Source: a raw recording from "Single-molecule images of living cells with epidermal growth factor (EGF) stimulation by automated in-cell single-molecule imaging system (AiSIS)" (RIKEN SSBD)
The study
An automated microscope took one short video-rate movie per well from the inner 60 wells of a 96-well plate, in sequence on one day (inferred from file names); 33 wells are available. In the group's paper on this system, serum-starved CHO-K1 (Chinese hamster ovary) cells expressing human EGFR-GFP were found, focused and imaged automatically, and a robot added EGF (up to 60 nM) or mock solution.

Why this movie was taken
It is one well of that plate series, made to record single receptors in living cells across many wells. Grey is EGFR-GFP in the basal plasma membrane, seen by TIRF with 488 nm light (label and optics inferred). A spot can be one receptor, a cluster or unresolved neighbours. Single panel, 37 µm across, 0.072 µm per pixel; 100 consecutive frames, 33 ms apart, 0 to 3.3 s. EGF dose or mock, and time since addition, are unknown; no addition is recorded during the movie. Frames were lightly smoothed and given one fixed contrast, without time binning or bleaching correction. The deposited 8-bit scaling may clip the brightest spots and prevents brightness comparison between movies.

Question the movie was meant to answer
How are EGFR-GFP spots distributed at the basal membrane, and how do their positions, number and brightness behave over 3.3 s?

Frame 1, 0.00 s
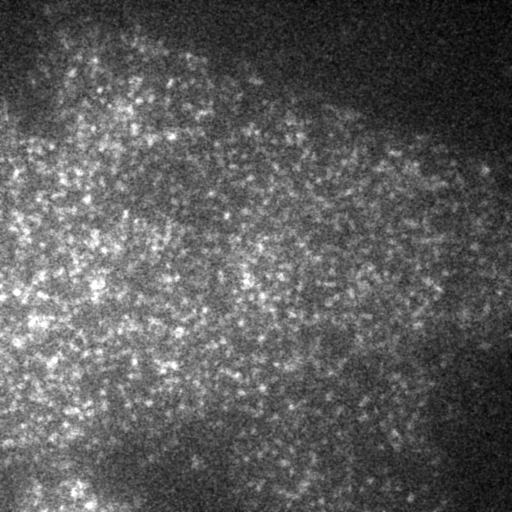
The receptors in view are EGFR-GFP molecules in the basal membrane of a CHO-K1 cell, a line with little or no EGFR of its own, so signalling would run mainly through the introduced human receptor. From other work, EGFR diffuses in the membrane as monomers and some preformed dimers. EGF binding stabilises active dimers, whose kinases phosphorylate each other's tails and recruit adaptors such as Grb2. Ligand-bound receptors also tend to slow, cluster and enter clathrin-coated pits. The movie can probe receptor density, movement and spot brightness over 3.3 s, but with dose and timing unknown, it cannot by itself say whether this cell is stimulated.

At the start, receptors are already spread across the whole attached footprint as densely packed spots over a diffuse haze, probably overlapping or fast-moving receptors plus some out-of-focus fluorescence. They thin toward the cell's margin, beyond which the glass is nearly signal-free. The close-up shows compact bright spots and irregular groups among many fainter ones; these could be clusters, coated-pit or endosomal accumulations, or unresolved neighbours. Dimmer patches inside the footprint may be membrane lifted from the glass or poorer in receptor, although uneven illumination could add to the gradient. A dim band sets off another bright area at the lower edge, possibly a neighbouring cell. Mobility cannot be judged from one frame.

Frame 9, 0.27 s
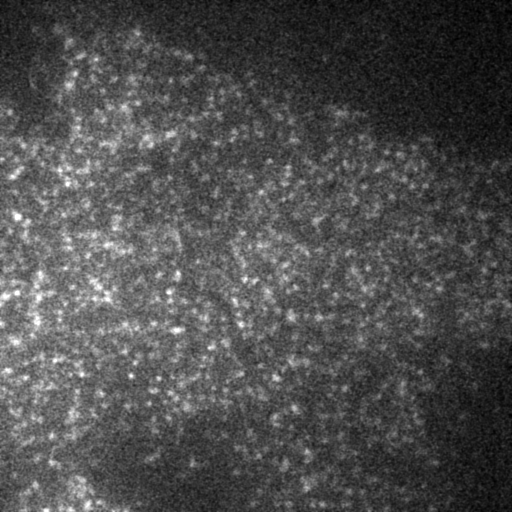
The receptors are rearranging laterally within a cell footprint that stays put. Over 0.27 s most faint spots lose their frame-to-frame identity, while a minority stay almost in place. In other work EGFR diffuses at roughly 0.1–0.3 µm²/s, enough to move about half a micrometre in this time, so mixing of mobile receptors at this density probably explains the reshuffling, along with GFP blinking and noise. One bright spot near the centre-left of the footprint persists throughout. It stretches into a short pair-like shape by about 0.1 s, then becomes somewhat more compact. This fits a slow receptor cluster with a close neighbour, but does not show dimerisation.

A faint row of signal beside it also persists, perhaps receptors along a membrane fold or a cytoskeleton-bounded strip. The haze and many spots dim modestly across the footprint. GFP bleaching is the likeliest cause, since endocytosis normally takes tens of seconds or longer, though a slight focus change could contribute.

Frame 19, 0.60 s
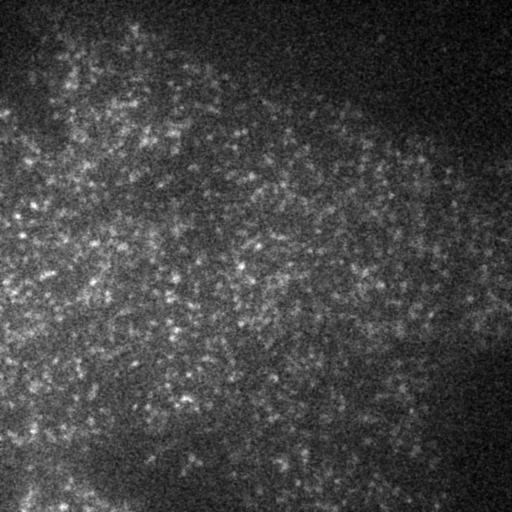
Receptors keep exchanging among local groupings while a few remain near the same sites, so the membrane holds at least two mobility behaviours. Near the left side, one bright spot stays almost in place and a close neighbour, clear from about 0.33 s, also persists, consistent with slow clusters or temporary trapping by the actin skeleton or coated pits. A brighter group farther into the cell, about 8 µm away, stays prominent until about 0.43 s, then breaks into fainter, separate spots. Receptors probably diffused apart, though bleaching or blinking would look similar.

The pair-like spot near the centre-left changes from elongated to irregular and ends as two spots roughly 0.7 µm apart. One of them still lies within about 0.1–0.2 µm of the original position, and only its neighbour has changed side. This favours an almost immobile receptor cluster with mobile or replaced neighbours over one rigid complex. The faint row beside it is no longer distinct, weakening the earlier fold or strip interpretation. Dimming continues across the unchanged footprint, as bleaching would predict; nothing shows internalisation.

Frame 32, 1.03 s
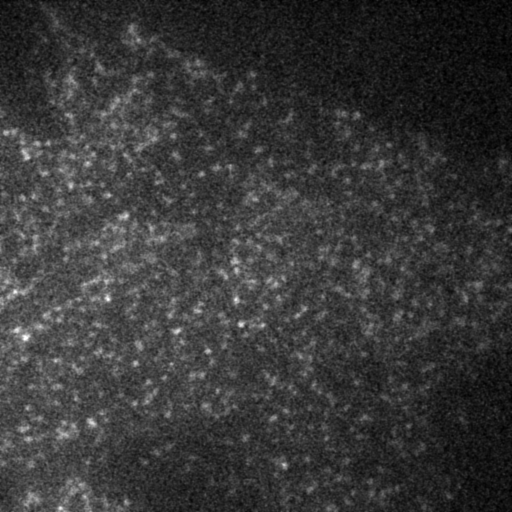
The receptors keep mixing, but as the footprint dims, receptor-rich strips stand out better on the cell's left side. Short parallel rows, hinted at by about 0.7 s, are clearest at 1.03 s. They probably trace membrane ridges, or membrane lying along actin bundles, with mobile receptors thinning or bleaching around them. This partly revives the fold or strip idea I had weakened, though elsewhere in the footprint, and chance alignment of spots remains possible.

A bright trio at the left side fades spot by spot, each near its own site: the upper one by about 0.73 s, the middle by about 0.83 s, while the lowest steps down near 0.90 s and is below half its brightness by 1.00 s. The stepped loss suits bleaching of a few GFPs held together. The middle site lights up again from about 0.93 to 1.00 s within 0.15 µm of where it went dark, so there blinking or refilling of a trap fits better than permanent bleaching. The centre-left spot of the former pair still holds its place, and one beside the rows brightens until about 0.93 s, perhaps through transient receptor gain, overlap or blinking. These are plausible slow or trapped receptors; clathrin association and EGF binding remain untested.

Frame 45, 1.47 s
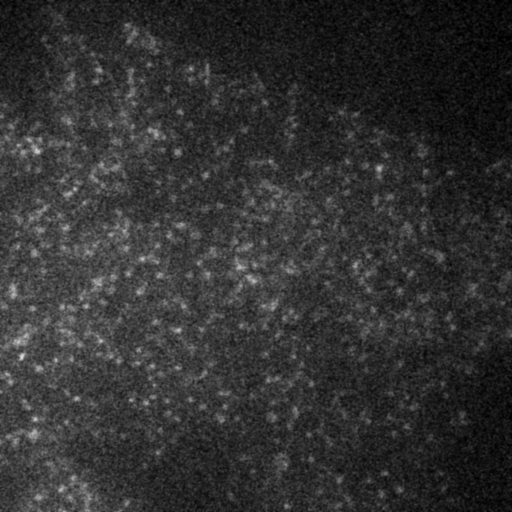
Receptors keep turning over within local patches, but some patches outlast the spots in them. The parallel rows on the cell's left side lose definition from 1.10 s and no longer stand out after about 1.2 s, so my ridge or actin-bundle reading there now looks too strong; chance alignment of mobile receptors explains them about as well. One linear enrichment does last. In the dim gap at the lower edge, a thin line about 2.7 µm long has kept its place since the first third of a second while the spots on it shift and change. EGFR there probably lies on a thin cell extension, such as a retraction fibre, or a membrane edge, though no membrane or actin label shows which.

A loose group near the upper row's end stays receptor-rich through 1.47 s while its spots change, as does another near the left-hand margin. These could be confinement zones, coated-pit sites or contact points that receptors enter and leave. A spot at the left side holds its site within about 0.2 µm, brightens around 1.27–1.37 s, then fades; a second receptor joining, an unresolved passer-by or blinking would fit. A brighter spot below it fades after about 1.13 s without visible travel, consistent with bleaching. The footprint holds, and nothing indicates EGF stimulation or uptake.

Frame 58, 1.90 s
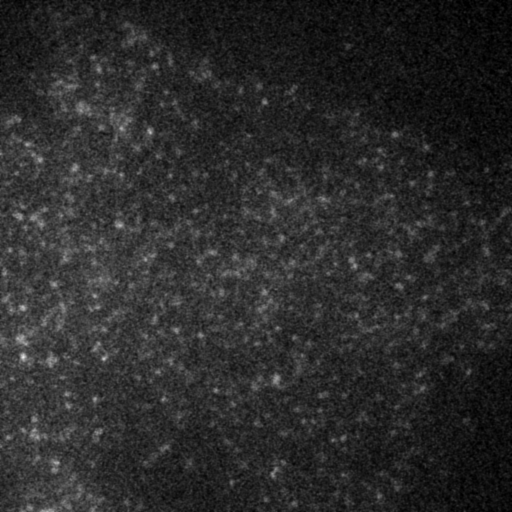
Receptors continue to exchange through the membrane, and one site now looks reused. Near the left margin, a bright spot seen at 1.47 s becomes indistinct, then a spot is prominent within about 0.1–0.2 µm of the same place from 1.77 to 1.90 s, below a patch that stays receptor-rich. A trap refilled by passing receptors would explain this, but so would a stationary GFP that blinked.

Higher on the left side, another spot holds its site from 1.47 to 1.77 s, with a neighbour about 1 µm away at 1.67 s, then is lost by 1.83 s. A third, at the left margin, becomes compact and bright at 1.67 s before fading nearly in place. Such endings suit bleaching or blinking of slow receptors, though quick escape from confinement remains possible.

The loose group near the former upper row thins by 1.90 s, so I would now call it a short-lived enrichment at most. The footprint keeps its shape as fluorescence declines gradually, consistent with continuing bleaching.

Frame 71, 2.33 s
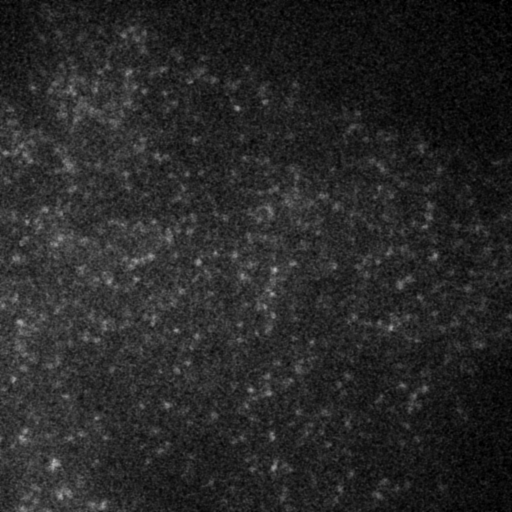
Receptors keep turning over inside a few enriched patches, and one patch now persists long enough to favour local confinement over chance overlap. Toward the left-centre of the footprint, a faint pair at 1.90 s becomes a bright group at 2.03 s. It contracts to fewer spots by 2.20 s, then appears as a dimmer row about 1.5–2 µm long at 2.33 s, still at nearly the same site. An actin-bounded strip or membrane ridge holding exchanging receptors would explain this, though neither structure is labelled and crowding could contribute.

The enriched patch near the left margin has now stayed brighter than its surroundings for more than 1.5 s while its spots change. The spot below it weakens after about 2.07 s and is dark at 2.30 s, so this occupancy of the site lasted about half a second; bleaching or escape would end it equally well. The centre-left spot first seen as part of a pair remains within about 0.1–0.2 µm of its place, far longer than the half to one second for which EGFR typically stays in one mobility state in other cells (PMC4648588), so it is more likely a fixed cluster or a refilled trap than one paused receptor. Higher up, another spot stays within roughly 0.5 µm, peaks around 2.20 s, then becomes more diffuse, as a slow receptor with a brief companion, or blinking, would. A curved group nearby lasts only about 0.1 s, as random encounters would. Gradual dimming still fits bleaching.

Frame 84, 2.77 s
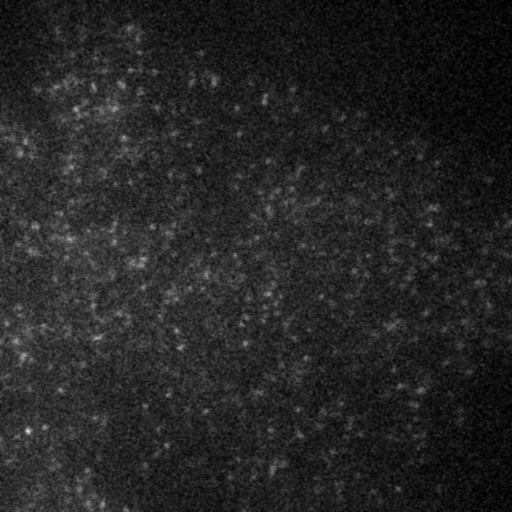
Receptors keep exchanging while the left-centre group holds its site, strengthening the case for slow or confined EGFR there. Its row tightens into a brighter, compact group, most clearly a close pair at 2.63 s, then loosens and dims by 2.77 s. The group has now occupied one micrometre-scale site for nearly 0.9 s, and although most of its spots change, one position at its upper end has been occupied, within about 0.1 µm, most of that time. A small trapping zone, perhaps an actin corral or coated pit, fits this better than a long ridge; neither is labelled, and the close pair need not be a dimer.

The left-margin patch also lasts, and the site just below it is used again: a spot reappears from about 2.40 s within about 0.1 µm of the one that had gone dark and remains to 2.77 s. Refilling of a trap or return of a blinking, immobile GFP would both do this; a chance visitor would rarely stay so long. A neighbour about 0.8 µm away appears with it, stays put until 2.70 s, then is lost without visible travel, fitting bleaching, blinking or escape. The footprint is unchanged, and nothing shows uptake or an EGF response.

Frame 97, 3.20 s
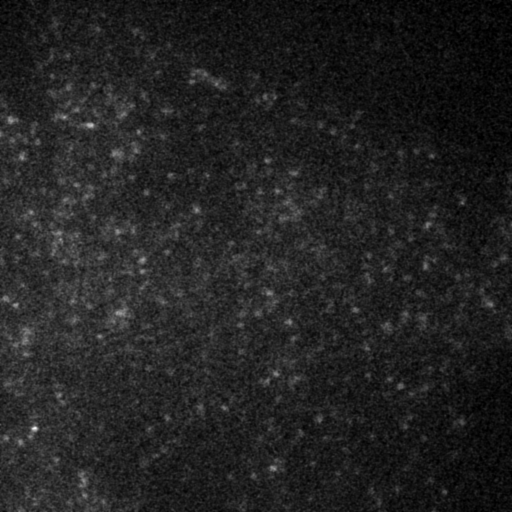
EGFR still exchanges within the left-centre group, while the spot at its upper end remains fixed. The group is most compact around 2.90 s and includes a close pair by 3.00 s, but the pair is lost by about 3.1 s. The two spots at 3.20 s, about 0.8 µm apart, are instead the upper spot, still within about 0.1 µm, and a new neighbour seen from about 3.13–3.17 s. They are therefore not the pair drifting apart. About 1.3 s at one site supports local trapping; the lost pair could have bleached or escaped, and nothing shows dimer separation or uptake. The centre-left spot, in place since the start, vanishes abruptly between 2.93 and 2.97 s. A cluster losing its last bright GFPs would fit, as would sudden release.

Near the upper margin of the footprint, separate spots at 2.77 s give way to a short oblique row, about 2.5–3 µm long, that holds its place through 3.20 s. Receptors probably concentrate in a membrane fold or ruffle there, where doubled membrane would also look brighter, or along an actin-bounded strip. The fainter line in the lower gap, longest near 3.10–3.13 s, is the one that has kept its place throughout, so chance alignment is unlikely. Its innermost spot shifts roughly 0.9 µm along the line from 2.77 to 3.13 s, as a receptor moving on a narrow extension would, or different receptors lighting up in turn. Nothing distinguishes EGF from mock treatment.

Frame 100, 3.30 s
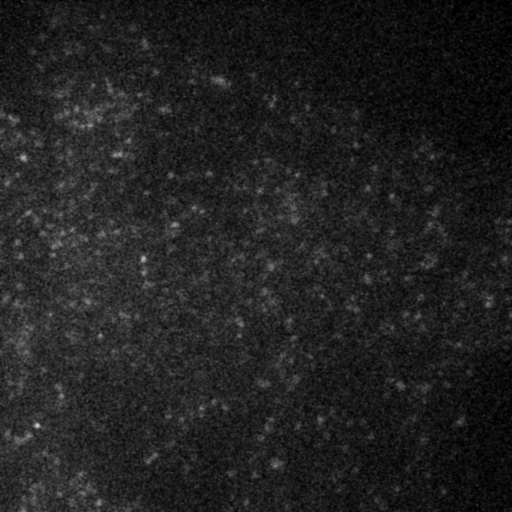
EGFR keeps mixing between local enrichments to the end, while the two left-centre spots stay in place. They lie about 1 µm apart at 3.30 s, with a faint third spot below. The upper one has held one position within about 0.1 µm since about 2.9 s and is somewhat brighter from 3.23 s; the lower one peaks at 3.27 s and then dims again. Such small rises suit blinking, or a second receptor arriving at a slow or trapped site, and are too brief to separate the two.

The oblique row near the upper margin shortens from about 2.7 µm to roughly 1.3 µm by 3.30 s: one end fades while the other stays as bright as before. A stable, evenly receptor-rich fold should not empty this unevenly, so I now give less weight to that reading; a brief receptor alignment or a shifting ruffle remains possible. Below the left-centre pair, another group spreads and fades over about 0.1 s, consistent with dispersal or loss of GFP signal.

Over 3.3 s, the footprint stays put and its signal falls to about a third, while mobile receptors turn over around a set of fixed sites, some occupied for most or all of the movie. Dimerisation, EGF response and internalisation remain unresolved.

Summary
EGFR-GFP lies across the basal membrane of this CHO cell, where most receptors probably diffuse laterally while others stay at fixed sites. Receptors form dense spots over haze at 0.00 s, and by 0.27 s only about a fifth of the bright spots still have a bright spot within 0.2 µm (about one in twenty by chance), while the footprint holds. The slow sites are long-lived: across the left and central footprint, about 60 positions were occupied for more than 60% of the movie, against none or one expected by chance. One holds a spot for all 3.3 s, and the centre-left spot, at first paired with a neighbour, stays until it vanishes abruptly at about 2.95 s. A bright trio at the left side fades nearly in place between 0.67 and 1.00 s, and its middle site lights up again at 0.93–1.00 s, so blinking or refilling joins bleaching as an explanation. The left-centre group forms from a faint pair at 1.90 s and is compact around 2.63 and 2.90 s; one of its positions stays occupied most of the time to 3.30 s. A row near the upper margin appears after 2.77 s and halves in length by 3.30 s.

Glass-corrected fluorescence falls to half by about 1.5 s and to a third by 3.3 s, ever more slowly, with no drift or visible defocus. Bleaching is the likeliest cause; the cell-free glass also darkens, so part of the raw loss is background. In other work EGF slows EGFR in CHO cells, from about 0.11 to 0.07 µm²/s (PMC6650801), and EGFR switches between free, confined and immobile states with or without EGF (PMC4648588). Fixed sites therefore do not report stimulation, and this movie shows no distinguishable EGF response, dimerisation or internalisation.

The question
Partly answered. The distribution is clear: EGFR covers the footprint unevenly, thins toward its margins, and is densest on the left at 0.00 s. Positions fall into two kinds: most spots reshuffle within tenths of a second, while a minority of sites hold or regain spots for seconds. Recurrence within 0.2 µm is still about 2.6 times chance after 1 s and 1.6 times after 2.7 s. Spots above one fixed brightness fall to about a quarter by 3.30 s; this need not mean fewer receptors. Single spots brighten, fade or vanish in place (0.67–1.00 s; 1.27–1.47 s; 2.95 s). Neighbouring frames share noise, as if averaged in pairs, so changes faster than about 0.07 s are blurred, and with early crowding I cannot assign receptor number, diffusion rates or stimulation state.

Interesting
1. Some sites are reused. The left-margin site is bright at 1.47 s, dim by 1.57 s, bright again at 1.77–2.07 s, dark at 2.30 s, and occupied again from about 2.40 to 2.83 s, each time within about 0.2 µm. Receptor traps, coated pits or a blinking immobile GFP could explain this. Confidence: high for recurrence, low for cause. Test: two-colour TIRF with clathrin or actin markers, compared with randomised tracks.

2. A thin line about 2.7 µm long in the dim gap at the lower edge keeps its place for the whole movie while spots on it shift and change, so EGFR probably lies on a narrow extension or membrane edge. The rows inside the footprint (about 0.6–1.2 s; 2.77–3.20 s) are briefer and could still be ruffles, actin-bounded strips or chance alignments. Confidence: high that the line is fixed, low for what it is and for the rows. Test: a membrane dye plus an actin label, with and without latrunculin.

3. The upper-left region keeps about 40% of its initial signal, the left-centre 36% and the left edge 30%, so the initially brighter left edge ends slightly dimmer than the upper left. Fresh receptors entering there, or uneven illumination, could explain it. Confidence: moderate for the difference, low for cause. Test: regional decay curves with a fixed-cell control, then FRAP.

